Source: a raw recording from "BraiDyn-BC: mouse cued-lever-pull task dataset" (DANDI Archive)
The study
25 water-restricted, head-fixed mice were trained over 15 sessions to pull a lever with the right forelimb within 1 s of a tone and hold it for water. The collection was made to relate cortex-wide activity to movement and to behavioural change during learning.

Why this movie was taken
It samples training day 10 in female VG1-GC#66 (VGluT1-Cre::Ai162, 145 days old), awake. GCaMP6s in excitatory neurons reports population calcium, not single cells, across the dorsal cortex through intact skull. Olfactory bulbs are at top, visual cortex at bottom, left hemisphere on the left. Left panel: blue-excited fluorescence, fixed contrast. Right: blue minus violet dF/F (brighter = more active) against each pixel's 25th percentile in the clip, -4.3% (black) to +25.9% (white); some blood-flow signal remains on vessels. The 59.4 s clip has 199 frames, about 0.3 s each (nine averaged), so faster events blur. Tones (0.2 s) with successful pulls: 3.9, 19.6, 46.2 s; water: 4.3, 20.0, 46.6 s. Pulls also occur without these tones; licks: 4.1-6.1, 19.8-22.6, 34.1-35.4, 46.4-48.3, 54.7-55.5 s. Spatial scale not recorded.

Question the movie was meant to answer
Does cortical activity change around tones, pulls, licks and other movement, and if so where and when?

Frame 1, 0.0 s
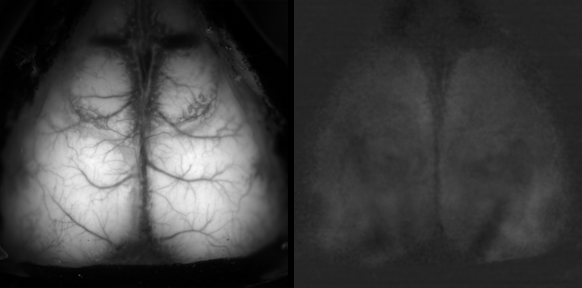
Excitatory neurons across both hemispheres of an awake mouse's dorsal cortex carry GCaMP6s, so each patch of signal sums calcium from many cell bodies, dendrites and axons. Frontal motor areas lie behind the olfactory bulbs, somatosensory cortex lies behind and lateral to them, retrosplenial cortex flanks the midline and visual cortex is at the back. The superior sagittal sinus and branching surface vessels absorb light and stand out dark in the raw fluorescence. Long-range cortical and thalamic connections couple these areas, and in other mouse studies movement and arousal often activate many at once. On day 10 of training, the tone should engage auditory and then motor circuits driving a right forelimb pull, with left sensorimotor cortex expected to contribute most, followed by licking and reward signals; GCaMP6s decay will outlast the spiking.

For now the cortex is quiet, about 4 s before the first tone: most areas sit near or slightly above their low-activity reference, with no focal sensorimotor activation. Right posterolateral cortex, around lateral visual areas, is modestly higher, about 4%, probably spontaneous activity. The dark oblique strip beside it, only about 1% above reference, crosses tissue rather than following a vessel and is also dim in the blue fluorescence itself, so those neurons are probably just less active.

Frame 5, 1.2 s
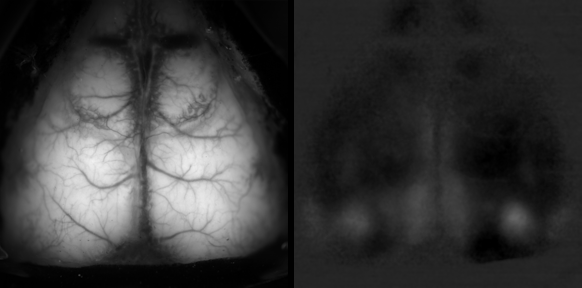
Visual and retrosplenial cortex become active on both sides while sensorimotor cortex falls quiet, almost 3 s before the first tone and without licking. Left posterior cortex rises slightly first, at 0.3 s. By 0.9 s excitatory populations at matching sites in lateral visual cortex are active in both hemispheres, and by 1.2 s the right focus is the stronger and retrosplenial cortex is raised along the midline. Such mirrored patches are common in spontaneous activity elsewhere; shared thalamic drive or callosal axons, which in rodents are dense near the lateral border of primary visual cortex, probably link them. No lever pull is recorded and body movement is below average; a visual input, eye movement or whisking cannot be excluded.

Somatosensory cortex, mostly on the right, drops below its reference by 0.9 s, then partly recovers, suggesting reduced firing as calcium clears. The weakly active strip in right posterior cortex deepens and widens by 0.6 s to about 4% below reference, so local activity there probably falls too.

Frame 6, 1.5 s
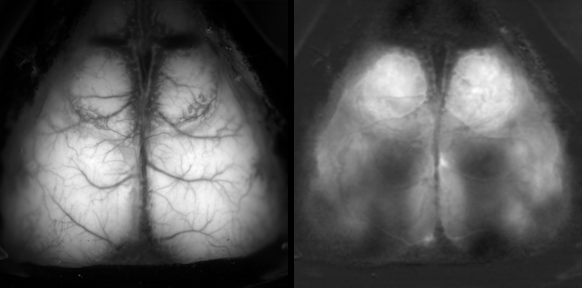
Excitatory neurons in frontal motor cortex of both hemispheres fire in a strong, nearly simultaneous burst, turning the earlier posterior activity into a cortex-wide event. Within one 0.3 s frame, GCaMP6s goes from about 1% below reference to 21-22% above it there. The blue fluorescence alone rises as much, with almost no matching violet change implied, so blood flow or brain motion explains little of it. Lateral somatosensory cortex, probably including face areas, and retrosplenial cortex also rise, to about 10-14%. Medial somatosensory-parietal cortex rises less, to about 5%, and a small right posterior patch stays low.

The first tone is still 2.4 s away, no lick or lever pull is recorded, and body movement averages half the session mean over these 2 s, so neither cue, reward nor a pull explains this. Whisking or an arousal shift could; corticocortical, callosal and thalamic loops probably recruit both sides together. Brief, symmetric frontal flashes above 10% also occur as epileptiform events in some GCaMP6 mouse lines, mostly of other genotypes [PMC5604087], which calcium imaging alone cannot exclude here.

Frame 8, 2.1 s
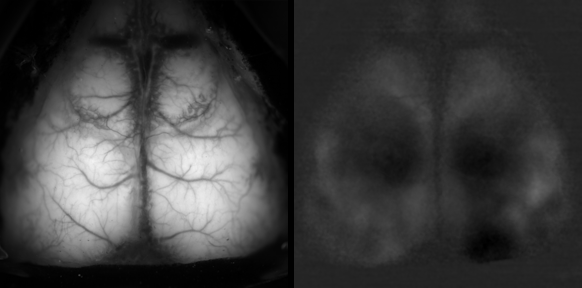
The cortex-wide event ends within about 0.6 s. Frontal motor signal loses about half its height by 1.8 s and is only about 3% above reference by 2.1 s, while the retrosplenial rise fades too. Right lateral somatosensory cortex, probably face or whisker areas, falls a little more slowly and is now among the most active regions, perhaps reflecting continued sensory input.

Medial sensorimotor-parietal cortex, including likely limb areas, sinks about 2% below reference on both sides. Reduced firing, possibly helped by local inhibition, could let calcium clear there; a delayed blood-volume rise that the violet subtraction missed could also contribute. The right posterior patch partly recovers, then darkens again.

Halving in about 0.3 s is quick but possible for GCaMP6s: in one transgenic line the half-decay in visual cortex averaged 0.36 s [PMC4177405]. The blue fluorescence falls just as fast, and violet changes by under 2%, so the 1.5 s peak was probably real calcium from a short volley, with little firing after it. The first tone is still 1.8 s away.

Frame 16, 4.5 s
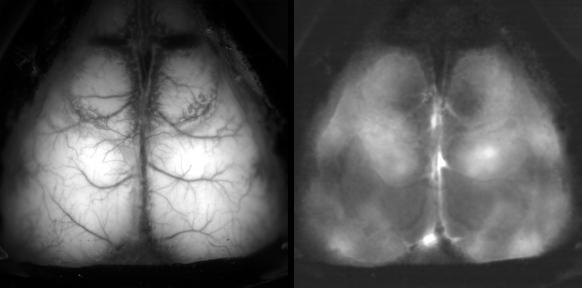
The first rewarded trial recruits excitatory neurons across both hemispheres, after a lull in which most of the cortex fell to or below reference by 3.3 s. At 3.6 s, still before the tone, right visual cortex rises while left stays low. The formerly dark right posterior patch joins it, so that tissue probably fluctuates spontaneously.

In the tone's own frame (3.9 s), as the pull starts, retrosplenial and lateral frontal cortex begin to rise. By 4.2 s GCaMP6s is broadly raised. By 4.5 s it concentrates in sensorimotor cortex, probably including limb areas, with lateral, possibly orofacial, somatosensory cortex also high; medial frontal patches rise with the rest but stay weaker. Raw fluorescence brightens at the same sensorimotor sites, supporting a calcium rise. Pulling, posture, licking, water and arousal overlap here, and could engage both sides through thalamocortical and callosal loops.

The compact right focus is at least as strong as the left (20 versus 16%), but the more anterolateral, probable forelimb, cortex is stronger on the left (18 versus 15%). Any bias for the right-forelimb pull is therefore partial and local. The fixed bright sinus signal more likely reflects blood or brain motion than spiking.

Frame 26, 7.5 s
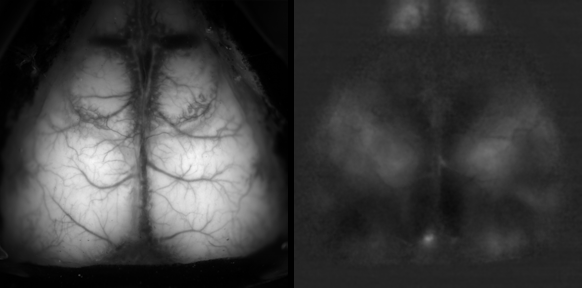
Excitatory neurons in sensorimotor cortex stay active through the drinking bout, during which the lever is also being pulled, while the broader recruitment narrows around them. The left forms a strip reaching anterolaterally, probably across hindlimb and forelimb areas, and peaks near 4.8-5.1 s, when its anterolateral part reaches 22% against 12-14% on the right. The right stays more compact and grows to 24% by 5.7-6.0 s. Blue fluorescence there is flat from 4.5 s, however, so that late growth comes from the blood-flow correction and may not be extra firing. The left's advantage in probable forelimb cortex fits the loaded right forelimb; posture and paw movements on both sides could sustain the pair.

Frontal cortex fades steadily from 4.8 s, before pulling and licking end at 6.1 s. The foci remain strong at 6.6 s, then lose most of their signal by 7.5 s, consistent with GCaMP6s decay after firing falls. Retrosplenial and nearby posterior cortex sink below reference.

Both olfactory bulbs rise from 5.1 s and peak at 7.2 s as cortex quiets. Mitral and tufted cells express VGluT1, so sniffing could drive this, though blood flow may contribute. The sinus signal halves by 5.1 s but lasts until licking and pulling stop, then vanishes by 6.3 s, so it follows the animal's movement rather than spiking.

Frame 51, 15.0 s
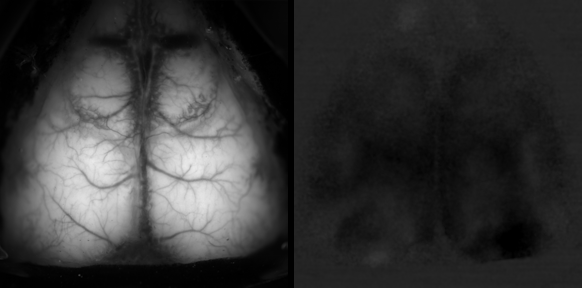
Between trials, with no tone, recorded lick or water, excitatory populations keep shifting between anterior and posterior networks, partly with brief lever pulls. Most cortex sinks into the deepest lull so far at 8.1 s, visual cortex lowest and limb areas just below reference. A lever pull at 8.4 s then coincides with renewed sensorimotor firing: both foci reach 6-7% by 8.7 s, the left extending further anterolaterally, while visual cortex is still below reference.

A pulling bout at 10.1-11.1 s brings a weak, broad rise in sensorimotor, right lateral somatosensory and visual cortex, the limb foci again near 6-7%, far below the 20% or so of the rewarded trial. By 12.3 s visual cortex has dropped sharply on both sides and frontal and lateral somatosensory patches are raised, resembling 1.5 s in weaker form. At 12.9-13.8 s the pattern reverses: retrosplenial, medial frontal and peripheral visual areas rise around a dimmer centre, probably primary visual cortex, while likely limb areas sink below reference. Body movement is low then, so arousal or spontaneous dynamics are likelier than posture, though blood flow could deepen the troughs. Limb areas refill to 5-7% by 14.1-14.4 s, after a pull at 13.9 s. By 15.0 s nearly all cortex is quiet, lowest in right visual cortex.

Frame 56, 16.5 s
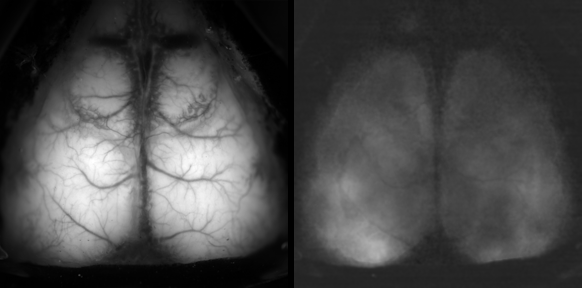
Excitatory neurons pass from a deep lull into a cortex-wide active state that starts at the back, about 3 s before the second tone and without recorded licking. At 15.3 s the lull deepens in lateral somatosensory and visual cortex on both sides. Visual cortex recovers first: a strip at its right posterior edge rises by 15.6 s and a left posterior focus joins by 15.9 s, with midline retrosplenial and medial frontal tissue, while lateral somatosensory cortex is still low.

By 16.5 s GCaMP6s jumps almost everywhere within one frame, highest in left posterior visual cortex and a left lateral patch, possibly whisker or auditory cortex. Right central visual cortex lags behind its margins. A lever pull at 16.3 s falls between these steps, so it could help drive the broad jump but not the posterior recovery that precedes it. Limb areas reach only 5-7% and body movement is low, which makes an arousal shift, whisking or visual input likelier drivers of the visual peak, through thalamic and neuromodulatory inputs. The posterior lead resembles the first seconds, but the frontal burst is missing, so the two events probably recruit different networks. The sinus stays low, making brain motion a less likely cause.

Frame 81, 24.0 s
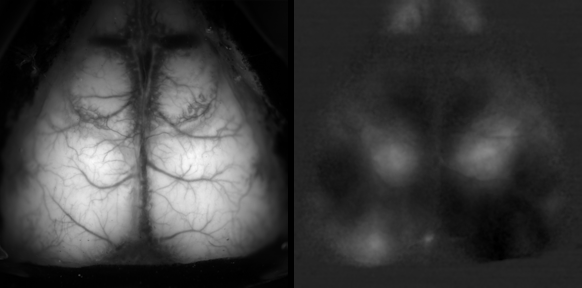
The second rewarded trial recruits much the same cortical network as the first, so this pattern is probably tied to the pull-and-drink sequence. Beforehand, the 16.5 s state grows into the strongest visual response so far, left visual cortex reaching 23% at 17.1 s, and narrows to visual cortex on both sides by 17.7 s. By 18.9 s most cortex and the olfactory bulbs lie below reference. Right visual and retrosplenial cortex rise at 19.2 s, again before the tone.

Cortex rises broadly at 19.8 s, as pulling and licking start. Medial frontal patches rise at once but fade first, so by 20.4 s activity is strongest in lateral frontal, sensorimotor and posterolateral visual cortex. Limb-related sensorimotor foci dominate by 21.6 s and outlast the licking, which ends with pulling at 22.6 s. At 24.0 s the right focus is slightly larger and brighter than the left, so the left advantage in extent is not stable; posture, paw use and indicator decay could explain the persistence. Visual cortex becomes lopsided, left active and right below reference.

The bulbs again rise late, peaking at 23.4 s, consistent with sniffing or blood flow. The sinus signal returns with the bout and ends within a frame of it, favouring a movement-linked change in vessels or tissue position over spiking.

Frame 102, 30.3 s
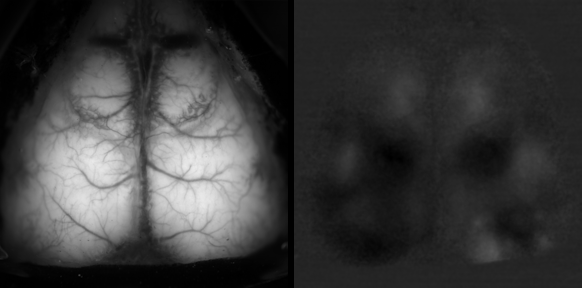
Cortical excitatory neurons leave the trial-linked pattern for shifting states punctuated by brief lever pulls, with no tone, water or recorded lick. A pull at 24.1 s is followed by a small rebound of both limb foci, so their persistence is not only indicator decay. At 25.2 s they still extend anterolaterally, the right more strongly; by 26.1 s they have largely faded. A broad rise accompanies a pulling bout at 26.4-27.5 s, strongest near 26.7 s in right posterior visual and left sensorimotor cortex, and gives way to quiet by 28.2-28.5 s.

Weak limb-area foci return at 28.8-29.1 s, just after a pull at 28.6 s, then sink below reference on both sides by 30.3 s as medial frontal patches and lateral somatosensory, possibly whisker, cortex rise. This resembles the opposition at 13.8 s, though now visual cortex is lopsided, low on the left with a raised right posterior edge. A switch from limb to whisker or orienting behaviour is one guess.

Sensorimotor rises of 4-8% with pulls alone are much smaller than the 15-24% of the trials, so pulling by itself recruits this network only weakly. The bulbs stay raised until 28.2 s, then fade. The sinus signal is weak here, at most 8% against 24% in the trials.

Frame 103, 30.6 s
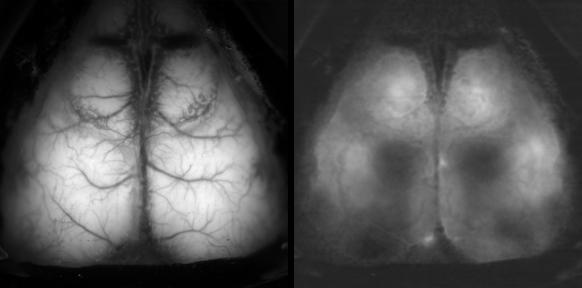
Excitatory neurons in frontal motor and lateral somatosensory cortex, probably including whisker or face areas, join a cortex-wide burst on both sides as the mouse begins an uncued lever pull (30.7-30.9 s), without a tone and 3.5 s before the next recorded lick. GCaMP6s climbs within one frame to 10-16% at these sites, and the strongest grow from the medial frontal and lateral patches already raised at 30.3 s. The burst therefore seems to amplify a network state that began before the pull. Retrosplenial cortex rises along the midline, while likely limb areas recover only to about 4% and left posterior visual cortex also lags.

This repeats much of the 1.5 s pattern, which had no recorded pull, and its weaker form at 12.3 s, so pulling is not required for it. Whisking, an arousal shift or preparation for movement could recruit both hemispheres through thalamic, neuromodulatory and callosal inputs. Blue fluorescence rises equally in the frontal areas with little implied violet change, so calcium dominates there; only the midline vessels carry a clear blood or motion component.

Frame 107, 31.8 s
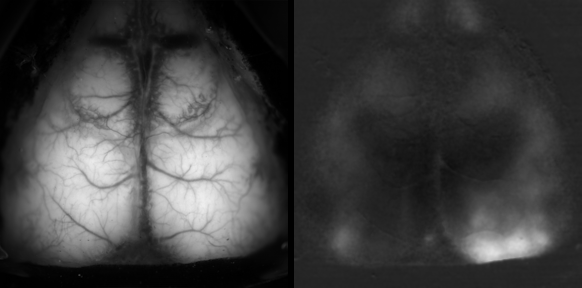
Excitatory activity moves from frontal and lateral cortex to the back of the brain, then most other areas shut down. By 30.9 s, during the pull, likely limb areas fill in to 9-10% and two right lateral patches peak, probably whisker or other somatosensory cortex and, behind it, auditory or association cortex. The hinder patch persists at 31.2 s as posterior visual cortex rises on both sides. By 31.8 s right posterior visual cortex has reached its highest level, while the left keeps only a small lateral focus. A shift from movement-related to visual processing is possible, but separate areas rising in sequence need not form one travelling wave.

Limb areas follow the burst by about one frame, so the pull may add its own sensorimotor response to a frontal-lateral state already under way. Limb and parietal areas then sink just below reference by 31.8 s. The blue fluorescence falls as much, and the implied violet change is under 2%, so firing probably stopped abruptly, with only a small blood or motion contribution. The olfactory bulbs rise with the burst and stay up as cortex quiets, without recorded licking, so they do not require drinking; sniffing is one guess.

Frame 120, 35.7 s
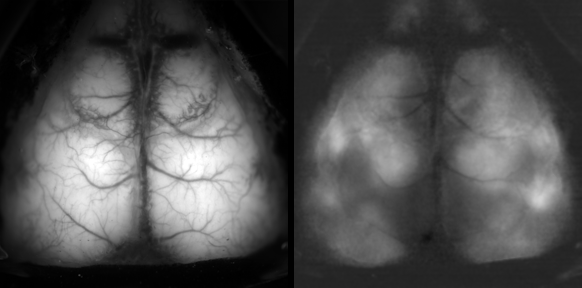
Excitatory activity passes from visual cortex to the sensorimotor network as the mouse pulls the lever and licks without a tone or recorded water. By 32.4 s most cortex is below reference, deepest in likely limb areas and left visual cortex, while right visual activity fades through 33.0 s. Left visual cortex then rebounds to 21% by 33.6 s, with retrosplenial and medial frontal tissue rising while limb areas stay low. Raw fluorescence brightens there too, supporting calcium. Body movement is at its lowest then, so visual input, eye movement or spontaneous alternation between hemispheres is likelier than a body movement.

With pulling (34.1-35.7 s) and licking (34.1-35.4 s), visual signal falls and both limb-area foci and lateral frontal cortex rise, to 12-15% in limb areas, while medial frontal patches rise first and then weaken. This closely resembles the rewarded trials: the network follows combined pulling and licking, and needs neither tone nor water, though reward expectation may contribute. After licking, lateral somatosensory or auditory patches strengthen, the right most, and the olfactory bulbs rise. The sinus signal flares at bout onset, flickers through it and is gone as licking ends, tying it to movement.

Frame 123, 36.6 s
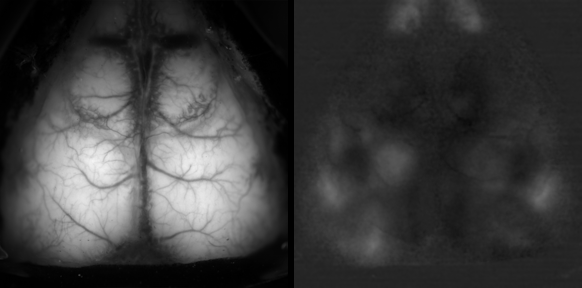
The sensorimotor network shuts down about 1 s after pulling and licking end, and activity contracts to a few separate populations. Frontal and limb-area excitatory neurons still hold most of their signal at 36.0 s, then GCaMP6s falls toward reference by 36.6 s, with medial frontal cortex and a patch lateral to the limb area, probably whisker cortex, at or below it. Blue fluorescence drops equally over sensorimotor cortex while the implied violet signal barely changes, so this is mostly calcium clearing after firing stops. The left limb focus outlasts the right, unlike after the second reward, so the side that persists varies between bouts, perhaps with paw use or posture.

The hinder lateral patches remain active on both sides as the patches in front fade, which favours auditory or temporal association cortex over somatosensory cortex. No tone sounds, so self-generated noise or spontaneous activity are guesses. Left posterior visual cortex forms a small new focus by 36.6 s, implying fresh local firing. The olfactory bulbs jump by 36.0 s, 0.6 s after the last lick and before cortex falls, then hold, so their rise follows the end of licking more closely than cortical quieting.

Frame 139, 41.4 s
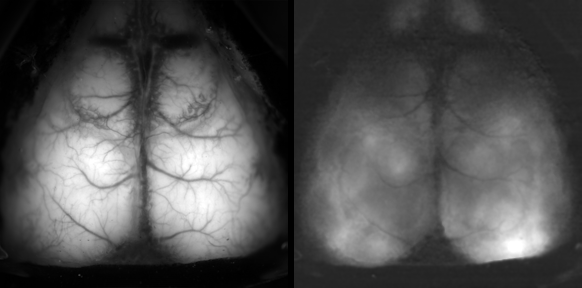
Excitatory neurons swing from a visual-cortex lull into a broad active state, with no tone or recorded lick but with an uncued lever pull. Visual cortex sinks below reference on both sides by 37.5 s, right deepest, while retrosplenial cortex stays slightly raised; by 38.1 s the trough has shifted to somatosensory cortex as small posterior visual foci appear on both sides. A modest broad rise at 39.0 s, just after a pull at 38.7 s, then leaves left visual cortex active and right visual cortex silent by 39.9 s, with weak paired foci in likely limb areas.

A second pull at 40.8-41.2 s coincides with the change. Limb areas climb to 10-12% on both sides, frontal cortex barely joins, and by 41.4 s right posterior visual cortex has gone from the deepest trough to 23%, with raw fluorescence brightening there, supporting calcium. The pull could account for the limb response; the stronger visual one is harder to explain by a forelimb movement. Left visual cortex rebounded similarly at 33.6 s, without a pull, so recovery from reduced firing may favour synchronous bursts; arousal or visual input could equally trigger this one.

The olfactory bulbs dip at 40.5 s and rise with cortex by 41.4 s, so their rise is not specific to cortical quieting.

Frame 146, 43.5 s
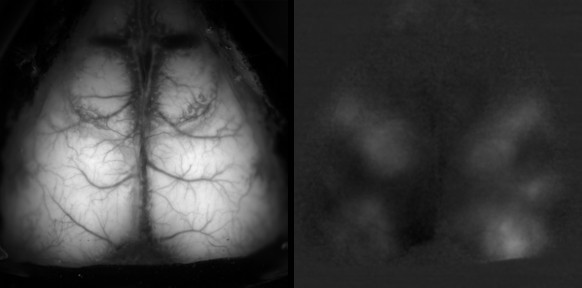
Excitatory activity contracts from the broad state into visual cortex, then the sensorimotor network re-forms around an uncued lever pull, without a tone or recorded lick. Right visual cortex stays at its peak through 41.7 s as other areas fall. It then fades over about a second, a pace that fits GCaMP6s decay as firing declines.

By 42.0 s the left limb focus is fading, yet by 42.6-42.9 s, just after a pull at 42.3 s, both likely limb areas and their anterolateral, possibly forelimb or orofacial, extensions are raised, the left more strongly (10 versus 8% anterolaterally). This implies renewed firing, and the left lead suits a right-forelimb movement. The network therefore does not require licking, though the response is about half that of the trials, so licking, longer pulling or arousal probably adds to it there.

By 43.5 s the limb strips weaken and the olfactory bulbs have dimmed. Left retrosplenial and adjoining medial visual cortex sink below reference while right visual cortex keeps a focus, so the hemispheres diverge; reduced local firing is likely, with blood flow possibly deepening the trough. A small right lateral patch, probably auditory or association cortex, stands out from 43.2 s.

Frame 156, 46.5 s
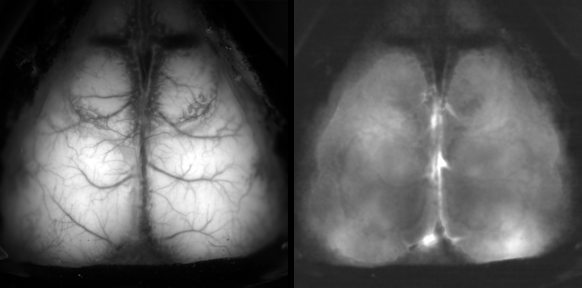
Excitatory neurons drop from an uncued sensorimotor-visual state into a lull, and the third rewarded trial then recruits cortex on both sides. At 44.1-44.4 s, likely left limb areas and right posterior visual cortex strengthen within a broad rise, with no tone, lick or lever pull recorded, so sensorimotor firing can also resume without any of these. It collapses by 45.6 s, leaving mainly right visual cortex active. Limb areas on both sides are still below reference at 45.9 s.

Cortex, including frontal and lateral areas, begins to rise in the tone's frame (46.2 s), which also contains the start of the pull. By 46.5 s, as licking starts and water arrives, GCaMP6s is raised almost everywhere, most in left sensorimotor and right posterior visual cortex; medial frontal cortex rises promptly with the rest. All three rewarded trials follow widespread quiet, perhaps because the mouse stays still before the tone, and in all three right visual cortex is already raised before the tone, so the tone did not start that focus. Pulling, licking and arousal probably drive the recruitment together. The midline sinus signal also returns, but the cortical rise is equally large in blue fluorescence with little violet change, so blood or motion mainly affects the vessels.

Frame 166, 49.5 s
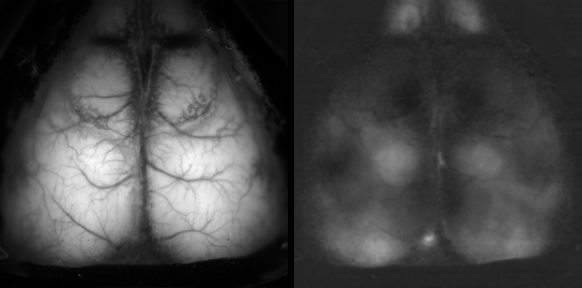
Excitatory neurons in visual cortex fire strongly on both sides just after reward, then activity narrows to the limb-area sensorimotor network as drinking ends. By 47.1 s posterior visual GCaMP6s reaches the top of the scale. The left had been only modestly raised, so new firing joined the right-sided activity that preceded the tone. Earlier rewarded trials lacked so strong a visual response, so arousal or visual input on top of an existing state is likelier than a fixed reward signal.

The left sensorimotor strip peaks first, near 47.4 s, brightest anterolaterally in probable forelimb cortex, where it reaches 23% against 15-16% on the right. The compact right focus peaks around 48.6-48.9 s after correction, but its blue fluorescence is then no higher than at 46.8 s, so the late peak may be blood-flow correction rather than later firing. As in the first trial, the contralateral bias expected from a right-forelimb pull therefore lies in the strength of left forelimb-area activity more securely than in timing.

The olfactory bulbs climb from 47.4 s and peak at 48.9 s, 0.6 s after the last lick. By 49.5 s the foci shrink to their posteromedial, probably hindlimb, parts, while medial frontal and left lateral somatosensory patches fall to or below reference, perhaps deepened by blood flow.

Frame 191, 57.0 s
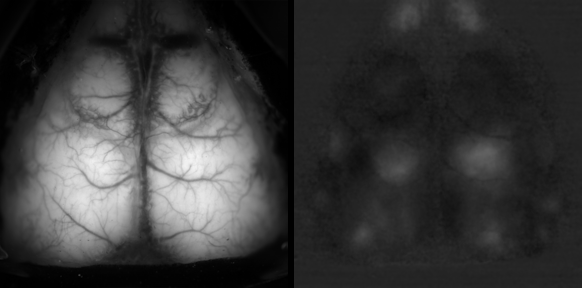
Excitatory neurons again assemble the sensorimotor network around pulling and licking without a tone or recorded water, then shut down to paired limb-area foci. Beforehand, those foci vanish by 50.1-50.7 s as retrosplenial cortex rises weakly and lateral somatosensory cortex falls below reference. After a lever pull at 50.9 s both limb areas reach 8-10% by 51.6 s, with posterior visual foci and no licking, so a pull alone can be followed by renewed firing. Visual cortex drops below reference at 52.8 s, as another pull brings little limb response.

With pulling (54.6-55.5 s) and licking (54.7-55.5 s), limb areas, lateral frontal and probable orofacial cortex rise together and peak at 55.2-55.5 s, while medial frontal patches stay weaker. Raw fluorescence brightens over the limb areas, supporting calcium. This repeats the 34-36 s bout, so movement or reward expectation can recruit this network without the cue. The right anterolateral, probable forelimb, cortex is now the stronger (21 versus 14%), the opposite of the first and third trials, and by 57.0 s the right focus outlasts the left. A right-forelimb pull therefore does not fix which hemisphere leads.

The sinus signal flares at 54.6 s, persists through the cortical peak and is gone by 55.8 s, just after movement stops.

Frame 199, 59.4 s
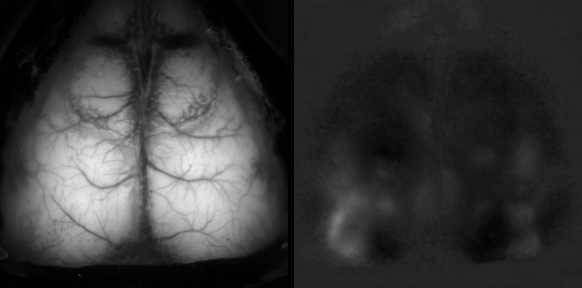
Excitatory neurons re-engage the sensorimotor network without a tone, recorded lick or lever pull, then activity passes to the lateral margins of visual cortex. Visual cortex falls below reference on both sides by 57.3 s and both likely limb-area foci weaken by 57.6 s. At 58.2-58.5 s the foci rebound, right brighter (11 versus 8%), with lateral somatosensory and probable auditory cortex. The limb foci had not simply been decaying after licking: firing resumed. No pull is recorded after 55.5 s, so a posture change, other paw movement or spontaneous activity is likelier. Midline vessels stay dark, so this rise lacks the earlier sinus flare.

By 59.1 s the network has collapsed, as fast in blue fluorescence as after correction and with almost no violet change, so firing probably stopped abruptly. A crescent of left lateral visual cortex is now active, with a weaker right counterpart, while medial visual cortex is low on both sides. As at 13.8 s, neighbouring visual populations oppose each other; visual input, arousal or spontaneous callosal coupling are possible causes. The crescent persists at 59.4 s as left limb cortex sinks below reference.

